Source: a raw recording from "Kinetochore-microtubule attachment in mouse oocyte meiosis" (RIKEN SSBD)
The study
The authors ask how the stability of kinetochore-microtubule attachments is controlled in space and time during meiosis I in mouse oocytes, and what part Aurora B and C kinases play.

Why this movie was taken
It is one of many raw recordings, apparently from a live-imaging set on kinetochores and chromosomes with the Aurora B/C inhibitor AZD1152. It is one of two from its session, probably consecutive parts. The archive says the drug was added 3 h after nuclear envelope breakdown, but the frame of addition is not recorded and the set may include untreated controls, so whether and when this oocyte was treated is unsure. Left: green, mEGFP-CENP-C (kinetochores); magenta, H2B-mCherry (chromosomes); confocal maximum projection of 17 planes 1.5 µm apart, so depth is lost. Right: transmitted light, middle plane only. Field 30 µm, 0.119 µm per pixel; 39 frames about 5.07 min apart, 0 to 192.6 min; stage at the first frame not recorded. Two frames are missing and black. Whole-field jumps are probably re-centring. Smoothed, gamma 0.8, fixed contrast per channel; bleaching uncorrected.

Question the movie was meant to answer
How do the kinetochores and chromosomes of this oocyte change in arrangement and position over the recording?

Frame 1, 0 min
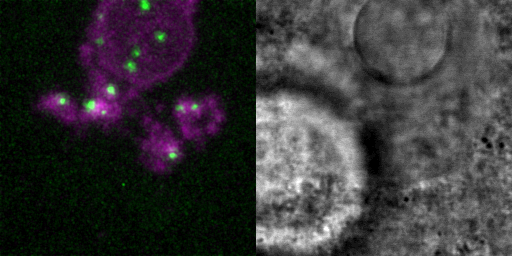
The system is a mouse oocyte entering meiosis I, where 20 bivalents (paired homologs joined by crossovers) must be captured by a spindle built without centrosomes. Each homolog's two sister kinetochores act as one unit, and CENP-C marks their inner, DNA-bound layer. In mouse oocytes generally, nuclear envelope breakdown is followed by condensation, hours of microtubule capture, and slow alignment and stretching of bivalents before anaphase. Aurora B/C destabilise wrong attachments, and the study asks how that activity is controlled; AZD1152 would probe it, but I cannot tell whether this cell receives it.

Here the oocyte appears to be still in prophase arrest or at the very start of resumption. A smooth nucleolus about 11 µm across persists in transmitted light, and H2B chromatin coats it as a diffuse shell, with loose, uncondensed clumps beside it. This resembles the surrounded-nucleolus state of fully grown oocytes. Only about a dozen CENP-C foci of unequal size sit on the shell and clumps. Some probably hold several telocentric centromeres clustered together, while others lie outside the imaged volume. No separate bivalents or spindle-like arrangement is visible. A faint curved line below the chromatin may be the nuclear envelope, but its integrity is uncertain.

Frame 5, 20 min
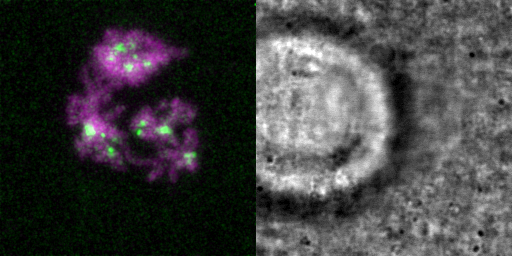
The oocyte is now committed to meiotic resumption: it dismantles its nucleolus while its chromatin condenses, which rules out the stable prophase arrest I left open. The nucleolus stays close to 11 µm through 10 min, then shrinks to about 7 µm at 15 min and a remnant of roughly 3 µm at 20 min. As it shrinks, the H2B shell collapses with it into a compact, brighter mass, which suggests that chromatin stays attached to the shrinking surface. Rising CDK1 activity probably drives both changes, though it is not measured here.

Away from the nucleolus, loose clumps resolve into short, rod-like threads by 10 to 15 min, and several CENP-C clusters open into smaller paired or grouped foci. Clustered centromeres are probably separating, but distinct bivalents cannot yet be traced.

The nuclear envelope probably breaks down between 15 and 20 min. A smooth, granule-free nucleoplasm still surrounds the nucleolus and chromatin at 15 min, but by 20 min granular texture has spread into most of it, and the chromatin as a whole has contracted from about 23 to 20 µm. With no envelope marker, the rupture itself is inferred. If the stated schedule applies, AZD1152 has not yet been added.

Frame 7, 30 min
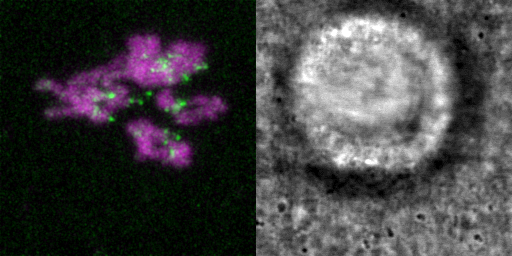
The chromosomes are finishing individualisation, and the kinetochores are becoming separate units. The dense mass formed as the nucleolus collapsed loosens into lobes by 30 min, and the H2B network becomes brighter, smoother-edged blocks as the thin strands between some of them disappear. Large CENP-C clusters at 20 min open into many smaller foci by 30 min. This supports the earlier reading that shared centromere clusters are coming apart, probably as condensation pulls chromosomes from one another, though bivalents still overlap too much to count.

Many foci now lie along the inner edges of the blocks, and a few sit in the gap between them with little H2B around them. Early microtubules could be drawing centromeric ends inward, but microtubules are unlabelled and projection could produce the same picture.

The refractile sphere about 18 µm across that now lies under the chromosomes in projection is not the nucleus. At 0 min it lay outside the nucleus, next to the nucleolus, and the other oocytes of this session contain one too. It is probably an oil droplet left by microinjection; injected oil droplets stay round and mobile in mouse oocytes (PMC7054987). The granule-free nucleoplasm has not returned, so the envelope has probably already broken down.

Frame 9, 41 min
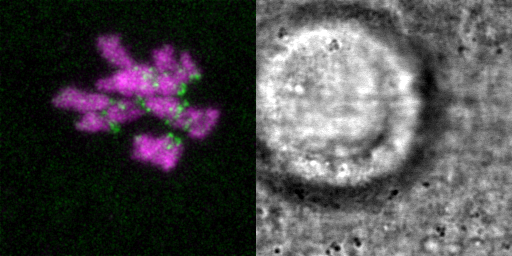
The chromosomes are now individual condensed bodies, organised with centromeres inward and arms outward. By 41 min the broad H2B blocks have become smooth, thick rods, several projecting radially, and the group has drawn in from about 22 to 19 µm along its long axis. Most CENP-C foci are small and lie toward the interior or along the gaps, with few at the outer tips. Mouse chromosomes are telocentric, so this is what inward-drawn centromeric ends with trailing arms would look like. In mouse oocytes generally, an early ball of microtubules gathers chromosomes this way before a bipolar spindle forms, which probably explains it here, although those microtubules are unlabelled. Some bivalents still overlap.

The refractile sphere, probably an injected oil droplet, shifts about 4 µm relative to the chromosomes. That shows movement between chromosomes and cytoplasm, but the sphere never enclosed the chromosomes, so it says nothing about nuclear confinement. No aligned plate is present, as expected this early.

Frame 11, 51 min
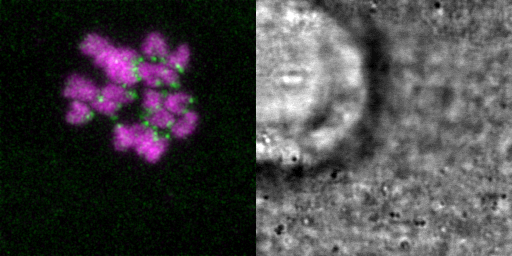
The bivalents are shortening and thickening into compact bodies, so condensation is still remodelling them after they became individuals. The long radial rods at 41 min give way by 51 min to more rounded, better separated blocks, and the group's long axis falls from about 20 to 17 µm while its short axis barely changes. Condensin-driven compaction probably contributes, along with inward gathering by unlabelled microtubules; tilting of rods along the projection axis could exaggerate the shortening.

The crowded CENP-C patches have opened into discrete foci, mostly along the gaps between blocks. Kinetochores therefore remain largely interior, with a few now toward the outside, but there is still no plate or clear bipolar axis.

The probable oil droplet recedes by about 5 µm relative to the chromosomes without deforming. Poor registration between channels is unlikely, because the nucleolus lay neatly inside its H2B shell at the start. The chromosomes and the droplet are therefore moving apart through the cytoplasm, although which one travels is not yet clear.

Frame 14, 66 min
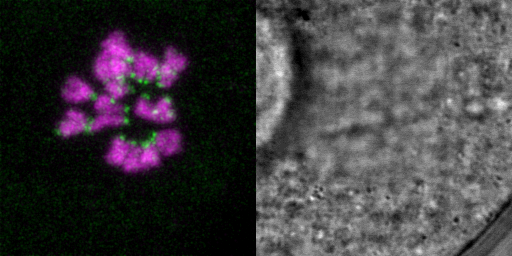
The bivalents are rearranging from a packed cluster into a partly hollow array with kinetochores facing inward. At 56 min the rounded bodies are distinct but still close together. By 66 min several have joined into an arc along one side, CENP-C foci line its concave face, and chromatin-free gaps have opened across the middle. The group's span stays near 17 µm, so this is internal reorganisation rather than further gathering. One explanation is a growing ball of microtubules that pushes arms outward while holding centromeric ends near its surface. In mouse oocytes generally, microtubules first form an apolar, spherical spindle, and chromosomes then move along its surface into a prometaphase belt (PMC12457643).

Here microtubules are unlabelled, but a smooth, granule-poor zone now surrounds the chromosomes, which fits a microtubule mass excluding organelles. Projection could exaggerate the gaps. A few foci face outward, and no plate or clear bipolar axis is visible.

The chromosomes move further from the probable oil droplet, by up to 10 µm since 51 min, as the cell edge enters view on the opposite side. This suggests that they are travelling toward the periphery, not only being re-centred.

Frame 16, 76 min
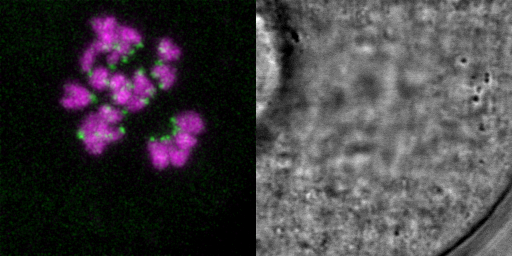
The bivalents are spreading apart while their kinetochores keep facing the spaces between them. The array's longest span grows from about 18 to 21 µm, mainly because one group of four chromatin bodies moves away as a unit, widening its gap from about 1 to 3 µm. Its CENP-C foci stay lined along the concave, inward face throughout, so these centromeric ends are not simply drifting at random. This fits the microtubule-ball explanation: an enlarging ball could carry bivalents outward on its surface, perhaps with chromokinesins pushing arms. The array also turns by about 20° while the oil droplet keeps its bearing from the chromosomes, so the chromosomes rotate within the oocyte rather than with it. Such turning suggests a mechanical link between bivalents, and turning out of the plane could produce some of the widening.

The rest rearrange locally: a bent body with CENP-C near both tips joins neighbours at the centre. In the cluster on the opposite flank from the departing group, two foci lie at opposite edges, about 4 then 5 µm apart. They could be homologous kinetochores pulled apart, but overlap prevents pairing them confidently. There is still no plate or clear bipolar axis.

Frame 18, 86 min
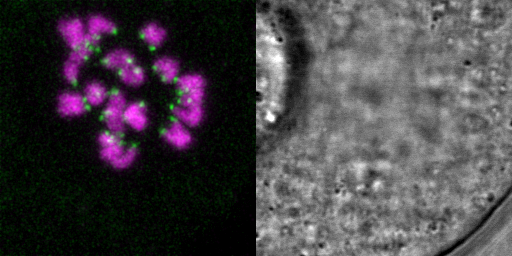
The bivalents stop spreading and rearrange into a rough ring, apparently around an expanded microtubule ball. The longest span stays near 21 µm. The group that moved away shifts along the periphery and reaches its isolated neighbours, nearly closing their gap. Most of the array also turns together by a further 20° or so. The oil droplet and the cell edge hardly change bearing, so this is probably rotation of the microtubule ball inside a still oocyte, added to individual chromosome transport. The cytoplasm around the chromosomes is now clearly poorer in granules than the rest, as expected where microtubules exclude organelles.

The central crowd opens into separate bodies, leaving a wide gap lined by CENP-C foci. This resembles an early prometaphase belt, but bodies still occupy the middle and the microtubules are unlabelled.

Several isolated bodies each carry two foci on their inward side, about 1–2 µm apart. These are probably single bivalents whose homologous kinetochores are not yet pulled to opposite poles. The opposite-edge foci I suggested were stretched homologs can no longer be paired, which weakens that idea.

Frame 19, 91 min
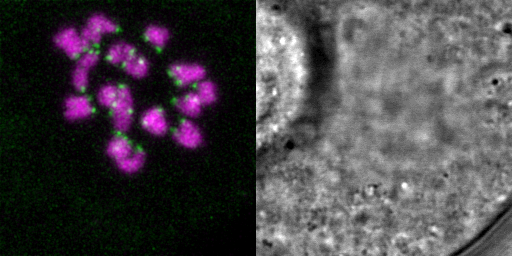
The bivalents keep trading neighbours on what is probably a microtubule ball, rather than settling into the ring-like belt I suggested. The array's span stays near 21 µm, and the flank group with inward-lined CENP-C loosens into distinct bodies, apparently taking in or overlapping the isolated bivalent next to it. In the middle, one bright body pulls about 2 µm away from its partner toward that flank, while a body on the other side closes up to the cluster it left. These opposed changes within 5 min exceed the small common drift, so individual bivalents are moving along or around the ball, though depth is lost.

Most CENP-C foci still face inward or lie between bodies, with no clear plate or stretched pairs. That suggests lateral or unstable attachments, which are typical at this stage but not resolved here.

The array lies in a granule-poor zone, its fine texture only about 60% of that of the surrounding cytoplasm, consistent with microtubules excluding organelles. The oil droplet beside it comes about 2 µm closer to the chromosomes, more than re-centring alone would explain.

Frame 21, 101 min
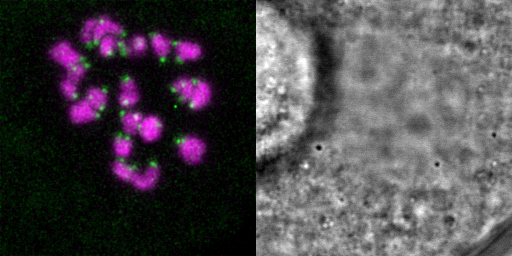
The bivalents are clearing part of the interior and lining up around its edge, so the prometaphase belt I set aside at 91 min becomes plausible again, though incomplete. Two interior bivalents move outward by up to about 2.5 µm and join the peripheral arc. On the opposite side of the gap, one body leaves its group along that arc while the isolated bivalent beyond it moves the other way. The central cluster first separates into three bodies by 96 min, then one crosses to the flank by 101 min. The whole array stays near 20 µm, so this is redistribution, probably on an unlabelled microtubule ball, rather than general expansion.

Most peripheral CENP-C foci still face inward. A column of bodies remains in the middle; one elongates with foci at opposite ends, from about 2 to 3 µm apart. This could be early bivalent stretching, but tilt or overlap could mimic it. No plate or common axis is clear. The lone speck without H2B appears only now, and is too sharp to read as a detached kinetochore.

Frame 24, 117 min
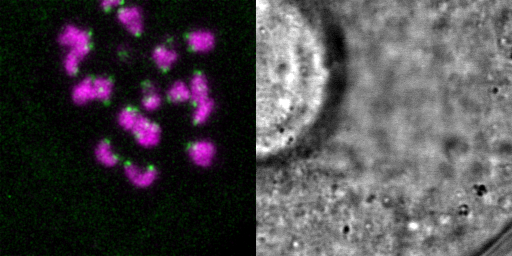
The bivalents disperse further and become more separate, so the belt forming at 101 min is not consolidating. Its arc breaks up by 112 min. Neighbours part on both flanks, and one lower body moves inward to join the central cluster. The array now reaches the field edge and at least 21 µm, so its full span is lost.

One bivalent in the former arc dims until mainly faint CENP-C foci remain, and the upper half of the central elongated body dims too. Both are probably leaving the imaged depth, not losing chromatin. That body's foci do not keep separating, which weakens my early-stretching idea.

A lower bivalent shows a clear bend, with CENP-C at both tips facing inward and its arms bowed outward, as expected on a microtubule ball. On the opposite flank, one body lengthens, its outermost foci going from about 3 to 6 µm apart. A middle focus makes two bivalents sliding apart as likely as one being stretched. No common axis or plate is evident.

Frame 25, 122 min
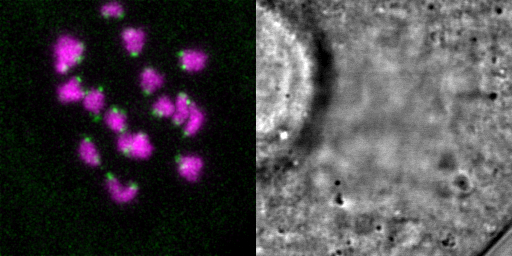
The bivalents continue to separate, and several now carry CENP-C at opposite ends, the first hint of a shared axis. On one flank, the lengthened body resolves into two narrow bivalents lying side by side. This supports the sliding explanation I left open at 117 min over one stretched bivalent. Each has foci near its ends, about 3–4 µm apart, if I pair them correctly. Some central bodies show end foci in roughly the same direction, along the array's long axis.

That could be homologous kinetochores beginning to face opposite poles as the microtubule ball elongates. However, isolated bivalents on one flank keep both foci inward, and the lower bent body barely changes, so biorientation is not established.

The array is nearly all in view again, about 23 µm long but still about 18 µm wide. A former arc member is no longer visible, and a small central body either leaves the imaged depth or joins the lower cluster. No plate has formed.

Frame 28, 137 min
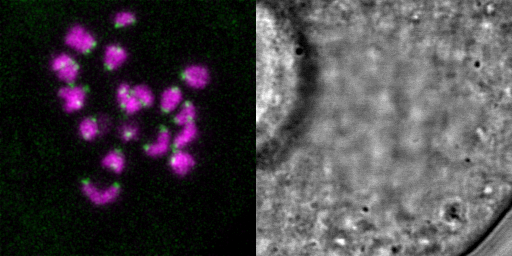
The bivalents keep exchanging places around what is probably the microtubule ball, while some homologous kinetochores come under more convincing opposed pull. A V-shaped bivalent emerges from the opening central cluster by 127 min and moves about 3 µm to the flank, its CENP-C tips still facing inward. The lower bent bivalent opens into a shallow U, and its foci go from about 3.1 to 3.7 µm apart, mostly in the last 5 min. Both shapes fit kinetochores held along the ball while arms are pushed outward, though rotation could account for the small widening.

The paired flank bivalents slide from side by side to end to end, and their neighbours close up into an arc. Several bodies carry foci at opposite ends, but others remain inward-facing. The array stays about 23 by 18 µm, so my suggestion that the ball was elongating gains no support. Dim central bodies probably cross the imaged depth limit. Without a plate, this remains prometaphase.

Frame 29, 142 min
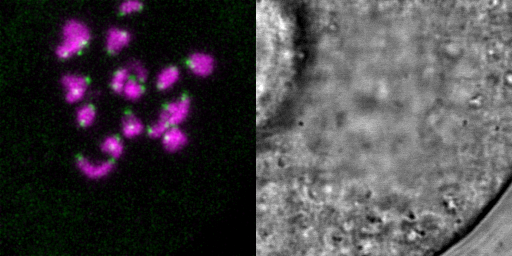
The bivalents remain in prometaphase, but three well-separated ones now give the clearest hint of a shared spindle axis. Each carries CENP-C at opposite ends along nearly the same oblique line, and all three axes turn by about 5–15° in the same direction while their spacing stays at roughly 2–2.7 µm. Maintained end positions fit opposed pull on homologous kinetochores. The array itself turns by only about 3° or less, so most of the common turn belongs to the bivalents pivoting in place, perhaps toward a shared direction of pull. The lower U-shaped bivalent lies across that line, its foci only slightly further apart at about 3.8 µm and not turning the same way, so the array has no common biorientation.

The lower bivalents move inward by about 1 µm relative to the rest, shortening the array from 23 to about 22 µm. The end-to-end pair and V-shaped bivalent crowd into one overlapping mass. In the centre, one body dims as another brightens and shows a second focus, which suggests movement through depth around the probable microtubule ball rather than chromatin loss. No plate is present.

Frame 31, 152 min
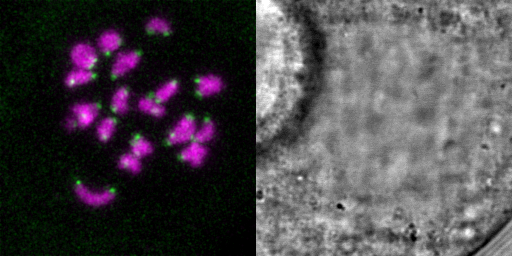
The bivalents show the strongest sign yet of opposed pull along a shared axis, supporting a spindle that is starting to bipolarise. At least five lie along nearly the same oblique line with CENP-C at opposite ends. Two of the three that defined this line at 142 min stretch: one from about 2.7 to 4.1 µm between foci, mostly in the last 5 min, another from 2.5 to 3.0 µm. A neighbouring central bivalent goes from about 1.7 to 2.5 µm. Tilt could lengthen one, but similar changes along one direction favour tension on homologous kinetochores, although the third hardly changes.

The bivalents also separate: the crowded flank mass resolves into three bodies, and the upper cluster releases one. The U-shaped bivalent moves outward, its gap to its neighbour widening from about 3 to 5.5 µm, so the inward shift at 142 min has reversed. It still lies across the shared axis, and two outlying bivalents keep both kinetochores inward. Biorientation is therefore partial, without a plate.

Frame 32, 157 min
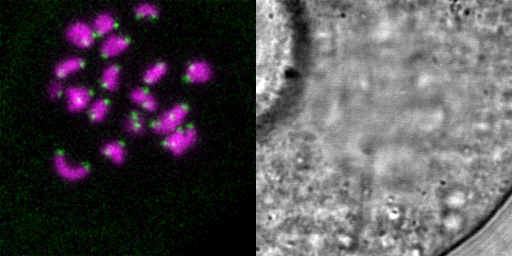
The opposed pull on the homologous kinetochores persists but does not build, so the bivalents remain partly bioriented in prometaphase. Several keep CENP-C at opposite ends along the shared oblique line. However, the bivalent that stretched to about 4.1 µm falls back to roughly 3.3 µm, and another returns from about 2.8 to 2.3 µm, while their neighbour holds near 2.4 µm. I should therefore soften my 152 min reading: the stretching was not sustained tension, and could reflect fluctuating attachments or tilt.

The bivalents also keep changing neighbours beyond the common drift. Three touching or nearly touching pairs separate, one from about 2.3 to 4.1 µm, with its inner member dimming around two CENP-C foci as it probably moves out of the imaged depth. On the flank across the central gap, two others crowd together. The U-shaped bivalent turns by about 15° and its foci draw closer, from about 4.2 to 3.6 µm, and the outlying bivalents still keep both kinetochores inward. No plate is forming.

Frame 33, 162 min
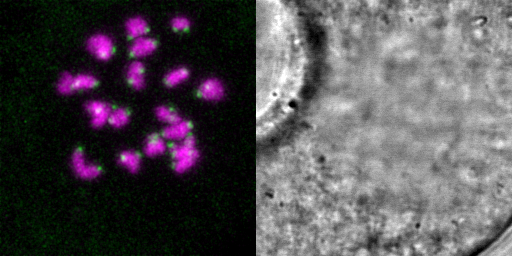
The bivalents pivot together while the array as a whole turns only slightly, which suggests that a common structure, probably the unlabelled microtubule mass, sets their direction. The chromosomes and cytoplasm share a drift of about 2.5 µm, so that part is whole-cell movement or re-centring. With it removed, the array turns by only about 5–7°, and bivalents still move about 1 µm against one another, so it is not turning as one rigid body. Most kinetochore axes turn further, by about 8–20° in that same sense, including the U-shaped bivalent's. Tilt in depth could contribute.

Sustained tension still does not develop. A central bivalent's CENP-C foci draw in from about 2.5 to 1.8 µm, a flank bivalent's apparently from 4.4 to 3.3 µm, and others barely change. Tilt could contribute here too, but this supports fluctuating pull over progressive biorientation.

Local regrouping continues: on one flank, two bivalents close from about 3.9 to 2.3 µm. The dimmed inner bivalent brightens again nearby, supporting movement through depth rather than chromatin loss. The outliers' kinetochores still face inward, and the array stays about 23 µm long, without a plate.

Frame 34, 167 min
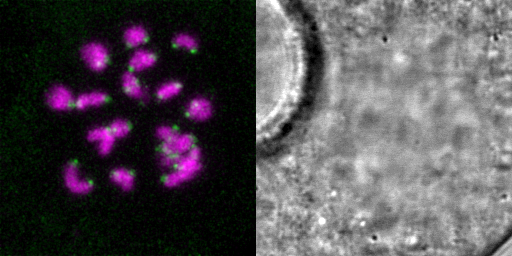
The bivalents stay in a scattered prometaphase array, regrouping locally while opposed tension remains uneven. Most of the movement is a shared drift of about 1.7 µm, plus a slight turn. Beyond that, one lower interior bivalent moves about 1.8 µm into the neighbouring flank cluster, where it dims and overlaps others. On the opposite flank, another bivalent that now looks V-shaped closes on its neighbour, its arms splaying outward, as expected if arms are pushed out while centromeric ends are held at the probable microtubule ball.

Two bivalents on the shared axis keep CENP-C at opposite ends with nearly constant spacing, about 2.4 and 2.9 µm. This suggests stable but moderate pull rather than progressive stretching. Beside them, two overlapping bivalents part from about 2.2 to 3.7 µm, revealing one with end foci about 3.3 µm apart; earlier overlap makes its apparent lengthening uncertain.

One upper outlier's kinetochores spread from about 1.2 to 2.4 µm yet still face inward, so tilt is as likely as biorientation. The array remains about 23 µm long, without a plate.

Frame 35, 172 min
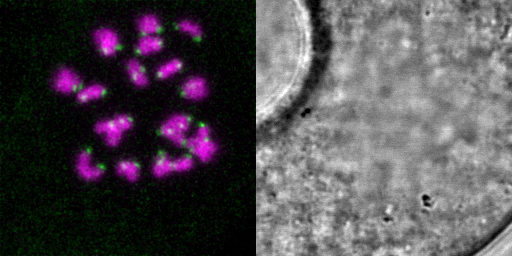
The bivalents still form a prometaphase array about 23 µm across at its longest, and the main change is that the crowded flank cluster loosens. Beyond a drift of roughly 1.7 µm shared with the cytoplasm, the cluster resolves into a multi-kinetochore group, an outer body and a lower end-to-end pair, with gaps between them. The cluster still contains overlapping bivalents, and I cannot trace which one had entered it.

Tension stays uneven. One bivalent on the oblique axis holds its CENP-C foci about 2.5 µm apart, but a flank neighbour's draw in from about 3.3 to 2.5 µm and the U-shaped bivalent's from about 3.0 to 2.4 µm. The upper outlier does the opposite, its foci continuing from 2.3 to 2.9 µm and now nearly at opposite ends. This makes opposed pull more plausible there than at 167 min, but it lies across the shared axis, so it does not support one bipolar direction. Tilt could contribute to each change. Fluctuating attachments around an unlabelled microtubule ball fit best, without a plate.

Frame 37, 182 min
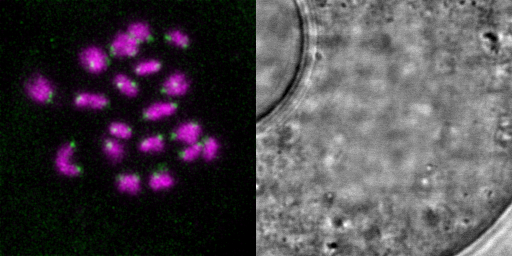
The bivalents are parting into single units while the array spreads, and the interior ones show the clearest shared opposed pull since 152 min. Two overlapping clusters open, so about 19 bodies can now be told apart, near the expected 20. The array widens from about 19.5 to 22.5 µm, mainly because a flank bivalent leaves its neighbour, their centres going from about 3.2 to 4.5 to 6.1 µm apart. Its CENP-C still faces inward, as expected for arms pushed outward.

The neighbour left behind stretches steadily, its end foci going from about 2.5 to 2.7 to 3.0 µm apart. One freed from the flank cluster holds about 3.6 µm, and another holds about 2.3 µm. Several interior bivalents lie within about 30° of one direction. Most of the traced kinetochore axes turn the same way by about 15–40° in these 10 min, although the bivalents' positions turn by only about 2°, so the bivalents pivot in place rather than riding a rigid rotation. That suggests partial biorientation on a bipolarising, unlabelled spindle whose axis is still settling, though tilt could contribute. Against this, the upper outlier's foci fall back from 2.9 to 2.3 µm, so its opposed pull was not sustained, and the U-shaped bivalent lies across the axis. There is no plate.

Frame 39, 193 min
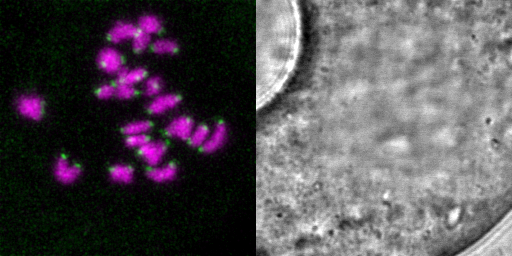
The bivalents begin gathering into a band, the first sign of congression and a more convincing bipolar spindle. Bodies on opposite flanks move about 2–3 µm toward each other, so this is more than drift. Apart from the outlying bivalents, the group narrows from roughly 13 to 9–10 µm across, and many CENP-C pairs lie across the band, as expected if homologous kinetochores face opposite poles.

One central bivalent's foci part from about 1.8 to 2.6 to 3.5 µm. The body stretching at 182 min thins in the middle as its end foci reach about 4.4 µm at 188 min, and they stay near 4.5 µm. It can be followed as one body with a focus at each end, so a single bivalent under strong tension is more likely than two lying end to end, though neighbours now overlap it.

Congression is incomplete. The far outlier falls further behind, its nearest interior neighbour going from 6 to 9 µm away, and the U-shaped bivalent keeps both kinetochores on one side, about 2 µm apart.

The recording ends in late prometaphase, without a tight plate or anaphase. If the envelope broke down near 15–20 min, AZD1152 at 3 h would come at about 195–200 min, just after this frame, so these changes are probably drug-free.

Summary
In meiosis I, a mouse oocyte must capture and align 20 bivalents with a spindle built without centrosomes. This oocyte leaves prophase arrest: its nucleolus shrinks from about 11 to 3 µm by 20 min, while chromatin condenses and clustered CENP-C foci open into separate kinetochores by 30 min. Granular cytoplasm replaces the clear nucleoplasm between 15 and 20 min, so envelope breakdown probably falls there, though it is not seen directly. By 41–51 min the bivalents are compact, with centromeric ends inward. From 56 to 122 min they spread from about 17 to 24 µm, with kinetochores mostly facing inward and only transient ring-like arcs. A granule-poor zone forms around them, clear by 66–91 min, and from 66 to 86 min the array turns about 40° inside a still oocyte. An unlabelled microtubule ball holding centromeres while arms are pushed outward probably explains this. From 122 min, some bivalents carry kinetochores at opposite ends, but their stretching at 152 min partly relaxes by 157 min. By 182 min about 19 bodies are distinct, and by 193 min most form a loose band with many kinetochore pairs across it. Late prometaphase is reached, without a tight plate or anaphase.

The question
The movie partly answers it. Kinetochores go from clustered on the nucleolar shell (0 min), to separate and inward-facing (41–117 min), to intermittently at opposite ends of bivalents (142–182 min), to widely paired across a band (193 min). Chromosomes go from a shell with clumps, to a compact group (51–66 min), a dispersed array (76–182 min) and a narrowing band (193 min). They also move away from a large droplet, probably injected oil, as the cell edge comes into view. The general order is clear, and another oocyte of the session passes through the same order to a band of stretched bivalents. Complete individual paths, many homolog pairings and true stretching are not clear, because depth is lost and bivalents overlap. With no microtubule marker, attachment state is inferred. The movie cannot show an Aurora B/C effect: treatment is uncertain, and the scheduled addition, about 195–200 min, probably falls just after the end.

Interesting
1. The H2B shell collapses as the nucleolus shrinks (10–20 min), so chromatin may stay tethered to it and help gather centromeres. The joint collapse is clear; tethering is a guess. Test by labelling a nucleolar protein and centromeres in 3D, or removing the nucleolus before resumption.

2. A bent or U-shaped lower bivalent, traceable frame to frame from 117 to 193 min, holds its kinetochores at its tips and stays off the main array. A crossover far from the centromeres could give this shape and make biorientation slow. Shape, lag and identity are well supported; the cause is not. Test with chromosome-specific FISH, MLH1 mapping in separate oocytes, and longer 3D tracking to anaphase.

3. Between 152 and 182 min, traced kinetochore axes turn the same way by about 20–60°, while the array of bivalent positions turns only about 5°. Kinetochore spacing also rises and falls (142–172 min) before the band appears. Bivalents may pivot to follow a spindle axis that is still settling, with attachments made and lost until it becomes bipolar. Confidence is moderate, since tilt contributes. Test with 3D tracking and labelled microtubules, adding AZD1152 during this window.

